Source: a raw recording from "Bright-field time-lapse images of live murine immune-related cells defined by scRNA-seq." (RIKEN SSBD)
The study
The depositors filmed single live mouse cells, then isolated each with an automated cell picker and assigned its type by single-cell RNA sequencing. One set covers three cell lines (T cell, leukemia, hematopoietic progenitor); the other covers primary blood CD4+ T, CD8+ T and B cells.

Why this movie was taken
It is one of many recordings made to pair label-free images with a sequencing-defined cell type, and was not chosen for any event. The cell was typed as the leukemia line; the file name suggests the three lines were imaged as a mixture. Greyscale bright field, 20x objective, one focal plane; brightness is optical contrast and depends on focus, not a reporter. 30 frames, 1 min apart, 0 to 29 min. The field is a 32 x 32 µm crop (0.08 µm per pixel as shown, enlarged 4x from 100 x 100 px), with fixed contrast and no frames averaged or dropped. The crop appears re-centred on the cell in each frame, so travel across the dish cannot be read, and neighbours or debris may shift because of it. Other cells in view are of unknown type. No treatment is recorded; medium, temperature and substrate are unknown.

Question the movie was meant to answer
No specific question is recorded; what do the shape, outline and internal texture of this cell look like over 29 min, and do they change?

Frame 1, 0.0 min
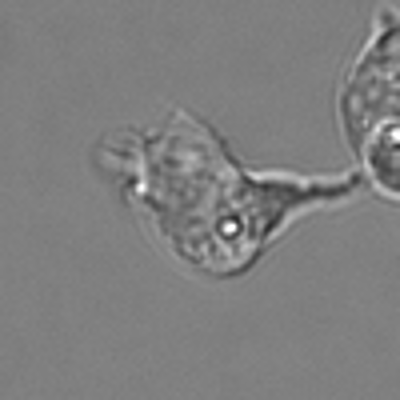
This is a single living mouse leukemia cell, typed afterwards by sequencing, and its motile machinery is already engaged. In leukocytes generally, Arp2/3-driven actin branching pushes out thin sheets at the front, while myosin II squeezes the cortex and pulls in the rear. The balance between them, together with adhesion, sets the outline. The recording applies no known stimulus, so it asks only how this form and its internal texture behave over half an hour.

The cell is strongly polarised rather than rounded as at rest in suspension. Its body, roughly 14 by 9 µm, carries thin, blurred folds at one end, probably ruffles or a lamellipodium lifting out of the focal plane. From the opposite flank the cytoplasm tapers into a stalk about 1.5 µm wide that reaches a neighbour and a small round body beside it. The stalk could be a trailing uropod-like tail held by adhesion, an exploratory protrusion, or a bridge left from division; one frame cannot decide. The cytoplasm is granular, with a roughly 2 µm refractile inclusion, probably a lipid droplet or vacuole, near the base of the stalk. No nuclear border is clear. The sharp, continuous membrane and lack of swelling suggest that the cell is viable.

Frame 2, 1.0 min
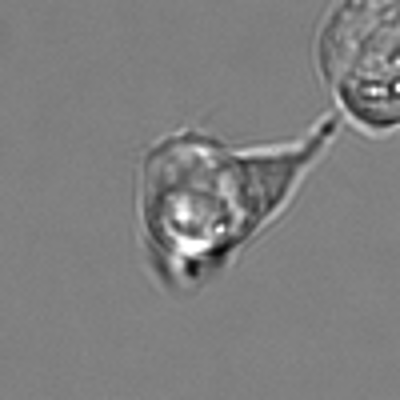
The cell has pulled its spread body in within a minute, while keeping its stalk pointed at the neighbour. The angular corner and the thin folds at the old end are gone, and the body is now a compact mass about 8 by 10 µm. This is fast enough for myosin II contraction of the cortex plus loss of front actin, though release from the substrate could do the same. Strongly refracting, blurred folds now sit on a different flank, about 125° from the stalk, probably a new ruffle or bleb rising out of focus. The stalk itself swung by only about 20°, too little to have carried the old folds there, but a roll about the stalk's own axis could have.

Cytoplasm fills a broader wedge at the stalk's base. The thin part now ends in a dense knob centred about 2 µm from the neighbour's border, with no link visible across the gap, so the two cells may be starting to draw apart. A bright inclusion persists but looks smaller, perhaps because the rounder cell shifts its focus. The small round body is no longer separate and may have been part of the neighbour.

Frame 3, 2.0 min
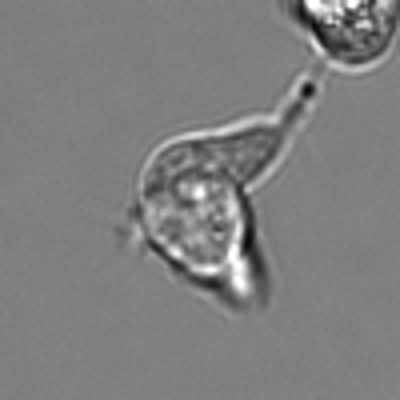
The cell is reshaping on two sides of its body while the neighbour draws farther from its stalk. Finely textured cytoplasm, with few large granules, now runs from the stalk base around one shoulder of the body under a smooth edge, while a flank roughly at right angles to the stalk has narrowed into a strongly refracting, blurred tip. The membrane pinches inward between that flank and the stalk base. Actin growth may be spreading the fine-textured region while myosin squeezes the refracting flank, although rolling of the whole cell could look similar. The blurred tip does not lie opposite the stalk, so the two do not yet define a front and a rear, and whether the stalk leads or trails stays open. Faint spikes on the flank more nearly opposite the stalk may be retraction fibres or small folds.

The stalk ends in a dense knob about 2 µm short of the neighbour, and a faint strand now shows across the gap, so a thin tether probably still joins the cells. A bright inclusion remains near the body's centre, but I cannot match it confidently to either earlier spot.

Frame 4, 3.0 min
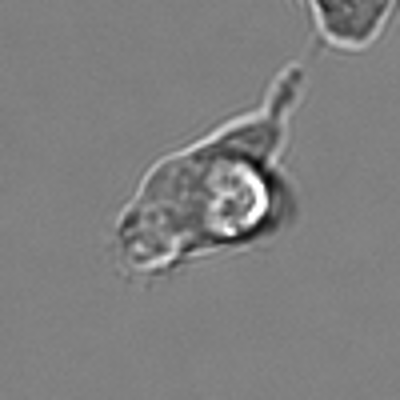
The cell has moved its thick, contracted region and spread a flatter lobe away from the stalk, so its polarity is still unsettled. The narrow blurred tip has been drawn in, and a rounded dome about 5–6 µm across now bulges beside the stalk base, its strong refraction suggesting a taller part of the cell. Finely textured cytoplasm extends the other way, making the body about 13 µm long. Cortical contraction may have pushed cytoplasm into the lobe while actin growth spread its edge, though rolling could also bring a different face into view.

Faint spikes border the lobe near where they stood before, so they may be filopodia at a new front rather than retraction fibres. The lobe lies about 160° from the stalk, which makes the stalk the likelier rear. The stalk has become thicker and blunter, its dense knob replaced by beaded cytoplasm, and a faint strand still reaches toward the neighbour across about 3 µm; it could be a tether or division remnant. The central bright inclusion is no longer distinct.

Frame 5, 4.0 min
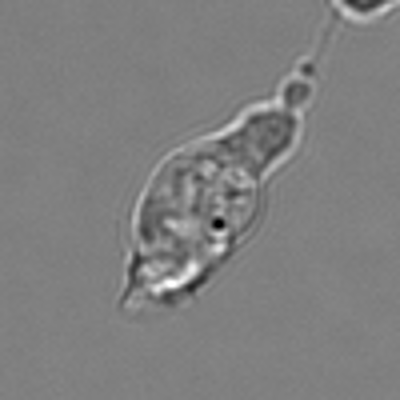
The cell has relaxed its dome and stretched along the stalk axis, so the dome lasted less than two minutes. The mottled body is now about 9 µm wide and tapers into a smooth, finely textured neck about 4 µm wide. The cortex there may have slackened, letting cytoplasm flow into the stalk base, though rolling remains possible. A refractile rim and sharp spike now mark the far end, probably a lifting fold and a retraction fibre or filopodium; the front is still undecided.

Beyond the neck, the stalk has become two beads, about 2 and 1 µm across. In other cells, raised membrane tension makes thin retraction fibres bulge in this way within tens of seconds (PMC11900186); weakened actin support could also do it. The strand to the neighbour now spans about 5 µm without visibly breaking. The gap has widened by roughly 1 µm per minute since the first frame, which favours a stretched tether or division remnant over an advancing protrusion.

A dense 1 µm granule has appeared, possibly the earlier inclusion, since defocus can invert its contrast.

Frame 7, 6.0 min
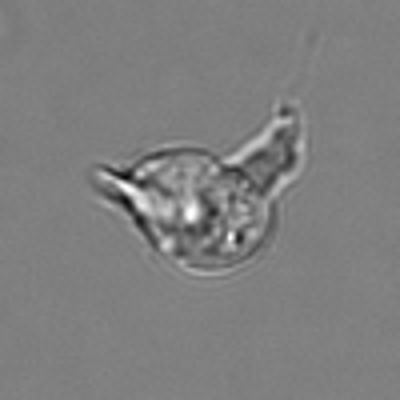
The cell is probably crawling or being pulled away from its neighbour, with the stalk as its rear. The neighbour has left view, and the gap beyond the stalk tip has grown from about 5 to at least 8 µm, though the neighbour could also have moved. The faint strand now carries a small swelling, and the stalk's tip granule drew away from it from about 3 to 6 µm in the last minute. The strand's far end is out of view, so I cannot tell whether it has broken.

Opposite the stalk, the cell first spread a ragged lobe with fine projections, probably an actin-rich lamella. Within the next minute that lobe was gone and a narrow, refractile ridge about 4 µm long stood on a neighbouring flank, about 115° from the tail, as if membrane were poorly attached and folding upward. The body rounded to about 12 by 10 µm.

The larger stalk bead has merged into a shorter, angular tail, so the pearling was reversible, perhaps through actomyosin contraction or inflowing cytoplasm; only the tip granule remains distinct. The dense granule stays near the same flank, which argues against a complete roll of the cell.

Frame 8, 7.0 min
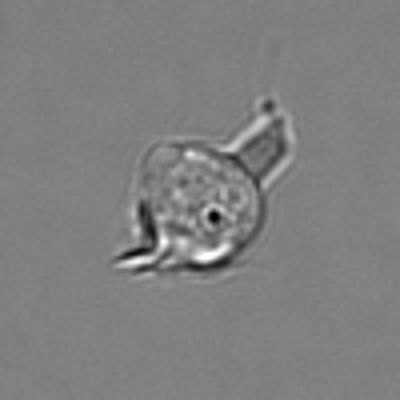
The cell has shifted its refractile fold around the margin to the side opposite the tail, while the tail stays in place. The ridge has left the flank where it stood a minute ago, and a smooth, low-contrast margin now spreads near there. The fold's base has moved about 5 µm along the edge, ending in a 3–4 µm spike that points directly away from the tail. Actin growth probably flattened the old site while a neighbouring stretch of membrane lifted or contracted; a travelling ruffle or partial rotation could look similar.

The tail is slightly shorter and straighter-sided, with its tip granule still distinct. The body's round border crosses its base, with mottled cytoplasm on one side and smooth material on the other. Organelles are probably excluded from the tail, perhaps because it is thin or filled with cortical actin. The swelling on the strand now lies about 4.5 µm from the tip instead of 6, so the strand may be slackening, tilting or being reeled in.

One sharp, dense granule lies within about 2 µm of the dense granule's former place relative to the tail tip, so it is most likely the same one. That keeps the case against a full roll.

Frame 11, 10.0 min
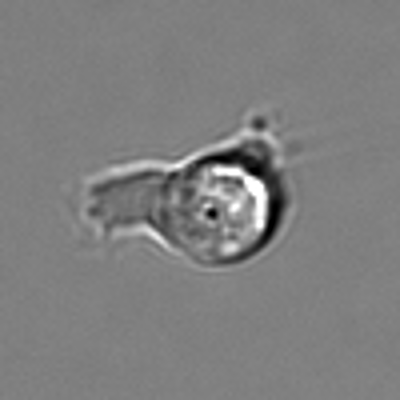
The cell now shows its clearest front-to-rear axis so far, with a flat lobe away from the tail and its granular body gathered toward the rear. The folded margin first flattened into a blunt, coarse-textured end, and the body then lengthened to an oval. In the last minute a smooth lobe about 6 µm long and 4–5 µm wide appeared while the body rounded to about 9 µm. The lobe's end lies no farther from the tail tip than the margin did a minute earlier, about 17 µm. The lobe was therefore probably left spread as the organelles and flanks drew back, rather than pushed out. Its ragged edge with short spikes favours an actin-rich sheet over a simple bleb. A strongly refracting crescent now curves around the tail side, and the body margin there overhangs the tail by about 1 µm more. Myosin II may be squeezing the cell and thickening the body toward the rear. Travel itself cannot be read.

The tail has shortened to a cap about 2 µm long, with its tip granule intact. Faint lines now fan out beside it, probably retraction fibres. The strand's swelling came within about 2 µm of the tip and then swung around the tail, so the strand is probably slack or detached. The dense granule remained sharp and near the centre, again arguing against a full roll.

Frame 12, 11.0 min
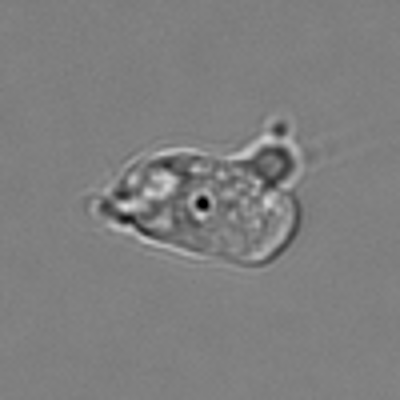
The cell has let its thick rear flatten and filled the former front lobe with granular cytoplasm, with little change in its outline. It stays about 16 µm long and is now 8–9 µm wide along most of its length. The strongly refracting crescent beside the tail has vanished within a minute, consistent with myosin-driven squeezing easing and the cell flattening, so that organelles spread forward again.

The lobe did not hold its broad edge, though: its end has narrowed into a refractile, folded tip, probably a protrusion that contracted or lifted. The smooth-edged margin beyond the tail base stands where the crescent's outer edge was, so it is probably the flattened rear of the body rather than a new protrusion. The sharp split into lobe and round body therefore lasted less than two minutes, although the axis itself remains.

The tail has rounded into a bead about 3 µm across with its tip granule intact, so membrane tension or internal pressure may have reshaped it. Faint lines still trail beyond it, supporting retraction fibres. The dense granule stays about 6–7 µm from the bead, arguing against a full roll.

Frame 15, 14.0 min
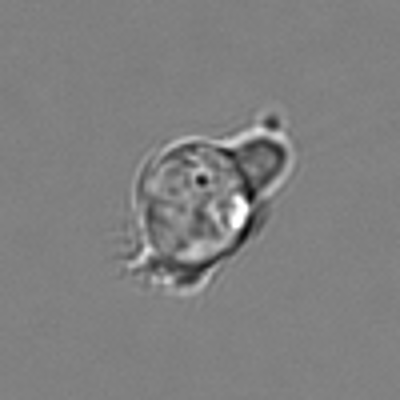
The cell has spread a front and then contracted back to a round body, without moving its activity to the tail side. Within a minute its folded tip opened into a broad, angular lobe, stretched between a tapering point and a corner with parallel spikes, as if a thin actin-rich sheet were held at a few adhesions. Within the next minute the point was drawn in and a strongly refracting fold gathered opposite the tail. The body is now about 9 by 10 µm, with a ragged, spiky ruffle still at that end and a thick refracting patch beside the tail, probably where the myosin-tensed cortex bulges upward.

The body margin that overhung the tail base drew back by about 1.5 µm as the front opened, as if cytoplasm left the rear for the new lobe.

The tail bead has broadened into a blunt, smooth lobe about 4 µm wide, sharply bounded from the granular body. Squeezed cytosol may have filled it while organelles were held back. Its tip granule persists, and the body's dense granule dimmed briefly, then sharpened, probably by changing focus.

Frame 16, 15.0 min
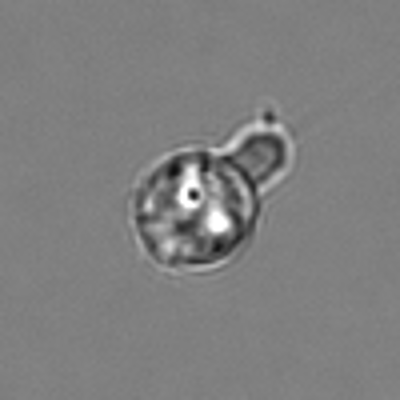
The cell has withdrawn its whole front and rounded up, leaving the tail as its only protrusion. Within a minute the ragged ruffle and its spikes have gone, and the body is now nearly circular in outline, about 9.5 µm across, under a smooth border. The cell's projected area has dropped by roughly an eighth, as expected if it has also grown taller. Actin at the front has probably disassembled while cortical tension pulled the membrane in, perhaps as adhesions there let go; detachment alone could look similar. The thick patch beside the tail has lost its dark outer rim, and a bright patch now lies about 1.5 µm farther in, so contraction no longer looks confined to that edge.

The tail lobe is still about 4 µm wide, smooth and free of visible organelles, with its tip granule attached. Its persistence suggests a cortex or adhesion separate from that of the front.

Inside, large, strongly refracting patches now stand out, one surrounding the dense granule. Organelles or vacuoles may be crowding as the body thickens, but a changed focal level could produce much of this contrast. The intact outline gives no sign of rupture.

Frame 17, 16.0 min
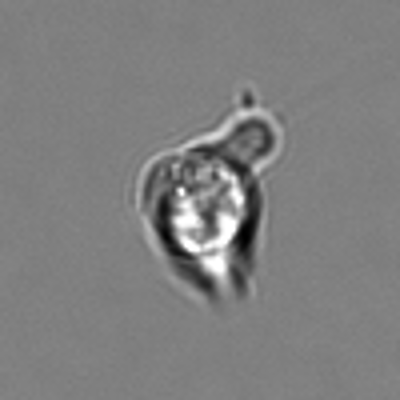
The cell has broken its round symmetry within a minute, so the uniform tension I inferred at 15 min was at most brief. Opposite the tail it now extends a tapering, blurred end about 4 µm long with strongly refracting streaks, lengthening the body to about 13 µm. Renewed actin growth there, or cortical squeezing that pushes cytoplasm forward, could drive this. The blur suggests a folded protrusion lifted off the surface, although tilting of the whole cell could look similar.

The granular interior now looks gathered into a strongly refracting mass about 6 by 8 µm, flanked by dark sides, as if the body has narrowed and thickened. A smooth, organelle-poor margin 2–3 µm wide covers one shoulder and runs into the tail's edge, probably as a thin lamella or shallow bleb.

The tail keeps its rounded lobe and tip granule through this change, which supports a locally stable rear. The dense granule is no longer distinct, so a partial roll cannot be excluded.

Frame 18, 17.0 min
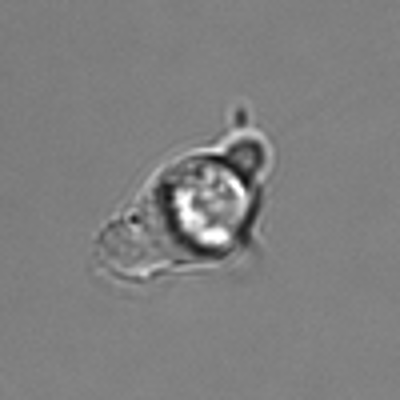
The cell has replaced its lifted, tapering tip with a flat front, restoring the front-to-rear axis last clear at 10 min. A thin lobe about 6 µm long and 5 µm wide now spreads opposite the tail, and the cell stays roughly 16 µm from front to tail tip, about as long as when the lifted tip was out. Its low contrast, fine texture and folded, ruffle-like edge favour an actin-rich lamella over a smooth, pressure-driven bleb. It lies beside the site of the old tip, so the smooth shoulder margin may have grown into it, or the tip may have swung round and flattened.

The thick, refractile body stays rounded, about 8 µm across, and sits toward the tail. Most organelles, probably with the nucleus, remain there, while cortical tension may keep it tall.

The tail has shrunk from about 4 to 3 µm wide, with its tip granule intact, suggesting cytosol drained forward or its cortex contracted. A sharp, dense granule in the lobe could be the body's lost granule carried forward, so it is no longer a reliable landmark for judging rolling.

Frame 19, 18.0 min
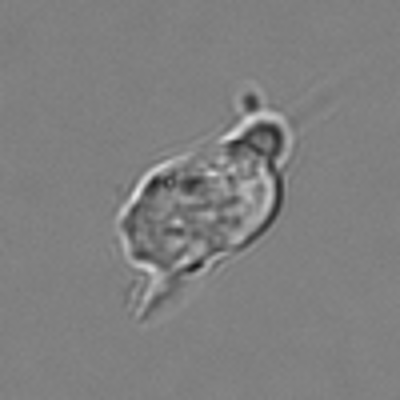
The cell has brought its thick body down into the new front, so the round mass and thin lobe of a minute ago are now one flattened, granular oval about 13 by 8 µm, plus the tail. Mottled organelles fill nearly the whole length, and the strongly refracting patches and dark body border are gone. Cortical tension around the body has probably eased, letting cytoplasm and organelles flow forward. This repeats the 10–11 min sequence of lobe first, body filling after, which suggests crawling-like cycles, although travel cannot be read.

As before, the front did not keep its broad edge: a tapering, folded projection about 4 µm long, with a parallel spike beside it, now extends from that end, probably a collapsed piece of lamella or one still held by adhesions.

The tail remains about 3 µm wide, organelle-poor and behind a fine boundary, with its tip granule attached. Faint straight lines again run beyond it along the cell's axis, supporting retraction fibres and a rear identity. The dense granule cannot be matched confidently.

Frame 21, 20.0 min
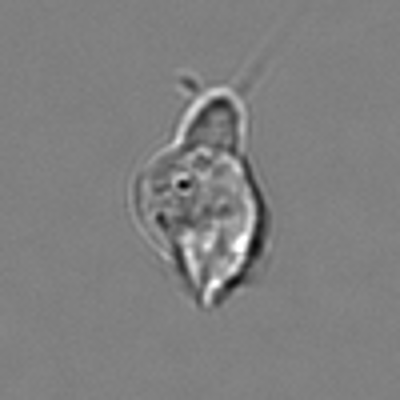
The cell has drawn in its former front and enlarged its tail, probably because contraction at one end drove cytosol into the other. The folded projection first shortened to a stub among strongly refracting patches, making the cell a teardrop with no clear border between tail and body. A minute later that end had tightened into a thick, refractile wedge. The tail had grown from about 3 to 4.5 µm long and wide, smooth-edged and organelle-poor behind a sharp, arched boundary. This resembles the filling at 14 min and fits pressure inflating a softer cortex, although new actin could also exclude organelles. The rear is therefore less stable than I suggested at 16 min, and a polarity reversal is possible.

A smooth margin 2–3 µm wide has spread along one flank, probably a thin lamella or shallow bleb. The cell's axis has swung by roughly 40°, while the faint lines beyond the tail turned much less, suggesting that the cell pivoted on substrate-held retraction fibres. The tip granule now looks rod-like and displaced sideways, and a dense body granule is sharp again, though its identity is uncertain.

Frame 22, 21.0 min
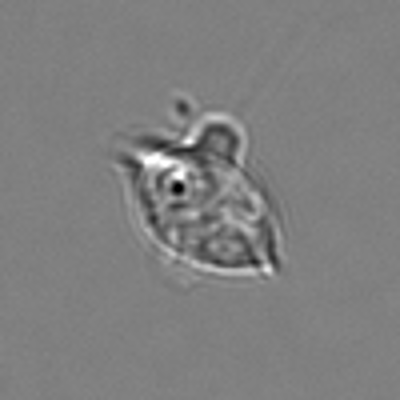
The cell has dropped its tail-ward swelling and stretched along a new axis, so the reversal I raised at 20 min did not develop. Within a minute, the tail has shortened from about 4.5 to 3 µm, still smooth and organelle-poor. This fits cytosol draining back as squeezing at the opposite end eased; the thick wedge there has relaxed into flatter, mottled cytoplasm with a small refractile point.

The body is now lemon-shaped, about 15 by 9 µm, and the tail sits on its side rather than at an end. Beside the tail, the smooth flank has drawn up into a strongly refracting, spiky fold, probably a ruffle or contracted lamella lifting off the surface. The opposing points suggest stretching between two adhesions or competing protrusions, so front and rear are again undecided.

The dense body granule stays near the tail base, arguing against a full roll. The tip granule now lies roughly 2 µm off the tail, without a visible link, and may have been left on the substrate or a thin fibre.

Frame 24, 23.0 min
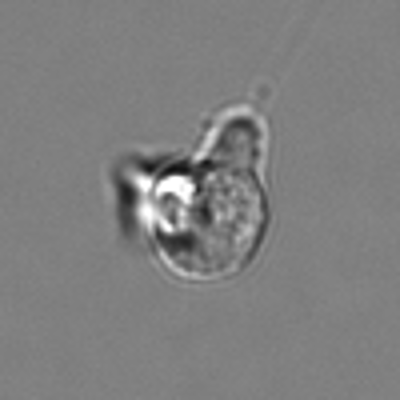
The cell has dropped its two-pointed stretch and rounded up, pushing its tail out again as a smooth, organelle-poor lobe about 5 µm long and 4 µm wide. Both points vanished within the first minute, as if their adhesions let go and cortical tension took over. Cytosol probably filled the tail while organelles were held back, as at 14 and 20 min, so the tail seems to work repeatedly as a soft outlet for pressure.

The front was less settled. A smooth margin and a small ruffled patch away from the tail gave way, in the second minute, to a tall, strongly refracting fold beside the round body, now about 9.5 µm across. The body's border shows through the blur, so the fold probably lifts out of focus and overlaps the cell.

The tail points along the faint lines again, favouring retraction fibres, and a faint granule sits there. The earlier displaced granule has faded against the tail's flank, weakening my suggestion that it was left behind. The dense body granule is lost, so rolling remains possible.

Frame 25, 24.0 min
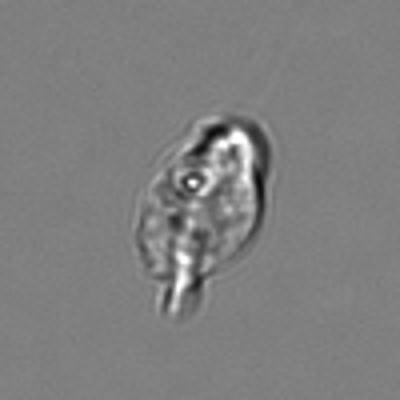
The cell has drawn its side fold back in and regained a long front-to-rear axis, now about 17 µm end to end. Within a minute the round body has become a granular oval about 9.5 µm wide. A blunt protrusion roughly 3.5 µm wide has emerged roughly opposite the old tail. The bright streak along it continues over the body, suggesting a folded actin-rich sheet partly overlapping the cell rather than a smooth bleb.

The tail is no longer a separate clear lobe. Mottled cytoplasm reaches toward that end, which is capped by a thick, strongly refracting crescent like the one at 10 min. Myosin II is probably squeezing the rear and pushing cytosol forward, though tilting could also hide the tail's boundary. The tail's separate identity is therefore less durable than I implied.

A ringed inclusion about 2 µm across with a bright core now stands out near the former fold. It could be the old dense granule at another focal level, a lipid droplet, or a macropinosome left by the collapsing ruffle; its origin was not seen.

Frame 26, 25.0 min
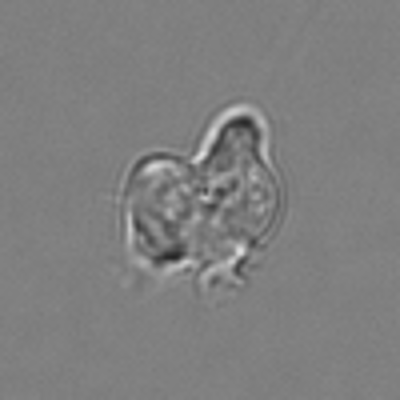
The cell has let its squeezed rear relax and spread sideways, turning a long oval into a lobed body about 13 µm across. The strongly refracting crescent at the tail end has gone within a minute. In its place is a blunt lobe about 5 µm long and wide, still pointing along the faint lines. Cytosol probably refilled a slackened cortex there, so the tail region is more persistent than I implied at 24 min, although its interior is now finely mottled without a sharp boundary.

Opposite the tail, the folded protrusion has shortened to a ragged stub about 2–3 µm long, probably a retracting lamella. Beside it, faint lines and a thin fringe skirt a smooth, rounded bulge full of granules. Contraction may have pushed organelles into this bulge. A cleft separates it from the tail, but the cytoplasm looks continuous, so a division furrow is unlikely.

The ringed inclusion has given way to small spots nearby, suggesting a focus change, though collapse is possible.

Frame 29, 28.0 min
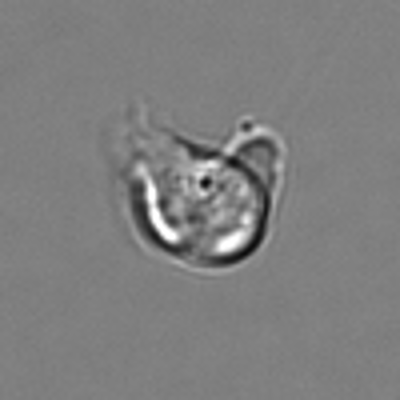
The cell has gathered its lobes into a tense, rounded body and moved its thin front along the margin. It first spread across the tail axis to about 14 µm, losing the ragged stub, growing a smooth bulge on one flank and bearing fine parallel spikes, probably filopodia or retraction fibres, on the other. A minute later the bulge and cleft had gone, leaving a teardrop with a ruffled, spiky end. The cleft's reversal further argues against a division furrow.

In the last minute the body rounded to about 9–11 µm, with strongly refracting crescents away from the tail, probably where myosin tension has thickened it. A faint, spiky veil now extends from the flank beside the tail, likely a lamella at a relocated front, although pivoting could contribute.

The tail has shortened to a smooth, organelle-poor lobe behind a sharp border, so the mixing seen at 25 min was temporary. A small granule sits on its edge again, possibly the old tip granule. The body's sharp, dense granule cannot be matched securely.

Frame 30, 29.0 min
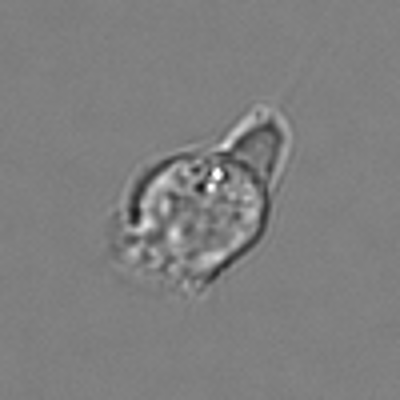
The cell has moved its active margin from the flank beside the tail to the side opposite it, restoring the front-to-rear axis for the last frame. The spiky veil is gone within a minute, leaving a smooth, sharp border. A ragged, organelle-filled edge about 8 µm wide has opened where the refracting crescents were. Actin growth has probably replaced contraction there, or a weakened cortex is letting granular cytoplasm out; partial rotation could also move the veil. The fading crescents suggest a flatter, less tense body, now about 11 µm across.

The tail has lengthened from about 3 to 4.5 µm and tapers along the faint lines, as if pulled by retraction fibres. It stays organelle-poor, with a granule at its tip. Two bright inclusions have appeared beside a dense granule near its base, perhaps vesicles or droplets at a new focal level.

Over 29 min, the tail region recurs while the front is repeatedly rebuilt; the movie shows polarity cycling, but cannot show net migration.

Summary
This leukemia cell behaves like a motile leukocyte without a settled front: one margin is rebuilt repeatedly while a tail region persists. In leukocytes generally, branched actin spreads thin fronts and myosin II tenses the cortex; here both are inferred from shape. At 0 min the cell was polarised, with a thin stalk reaching a neighbour. The gap at the stalk tip then widened by about 1 µm per minute, bridged by a faint strand, and by 5 min the neighbour had left view. The stalk pearled (4–5 min) and shortened into a tail. Thin, ragged lobes appeared mostly away from the tail (5, 10, 12, 17 min), and within a minute or two filled with granular cytoplasm or collapsed into folds. From 6 to 17 min the distance from tail tip to farthest front edge mostly stayed near 17 µm, so these lobes mainly redistributed cytoplasm rather than lengthening the cell. The cell rounded to a near circle at 15 min, stretched between two points at 21 min, rounded by 22 min and spread sideways at 25 min. The tail shrank and refilled, usually excluding visible organelles, perhaps as a soft outlet for pressurised cytosol. From 10 min faint straight lines, probably retraction fibres, ran from it. At 29 min a ragged edge again lay opposite it. Actual migration cannot be read.

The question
The movie answers the descriptive question clearly for outline and only partly for internal texture. The outline changes from minute to minute: stalked and angular (0 min), rounded with a refractile ridge and tail (6 min), nearly circular with one smooth lobe (15 min), lemon-shaped (21 min), and rounded with a ragged edge and tapering tail (29 min). The membrane border stays largely sharp, with no sign of rupture or completed division. The cytoplasm remains granular and the tail mostly smooth. Bright and dense inclusions come and go. A bright-cored, ringed inclusion (0, 24 min) and a dense granule (4 to 15 min and later) could be one droplet whose contrast reverses with focus, but one focal plane cannot prove it or exclude rolling. No nucleus is clearly resolved. One cell cannot show whether these features distinguish leukemia cells from the other lines: two other leukemia cells in the set also trail faint straight lines, but a progenitor cell shows a similar smooth, organelle-poor lobe.

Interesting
1. The tail usually stays organelle-poor behind a sharp, arched boundary (15, 20, 29 min). This differs from the classic T cell uropod, which holds the microtubule-organising centre and most microtubules (PMC2808253). The boundary could be a cortical actin barrier left after a bleb, or simply the edge of a thick body. I am confident of the pattern, not the cause. Imaging F-actin, membrane and organelles in 3D, with myosin inhibition, would test this.

2. The front cycles through spreading, filling or folding, and rounding, while the tail recurs. This could reflect weak adhesion or excitable actin signalling with a more stable rear. The faint lines beyond the tail swing by about 50° from 10 to 29 min, so the cell probably pivots on them. I am fairly sure of the cycling, less sure of a shared rear identity. Uncropped, faster imaging with actin and myosin reporters on substrates of different adhesiveness would help.

3. The stalk toward the neighbour beads at 4 min and is drawn in, leaving a faint strand whose swelling came back toward the tail from 6 to 9 min. It could be a division remnant, a membrane tether or a retraction fibre; confidence is low. Earlier filming, plus tubulin and midbody markers, would separate these.

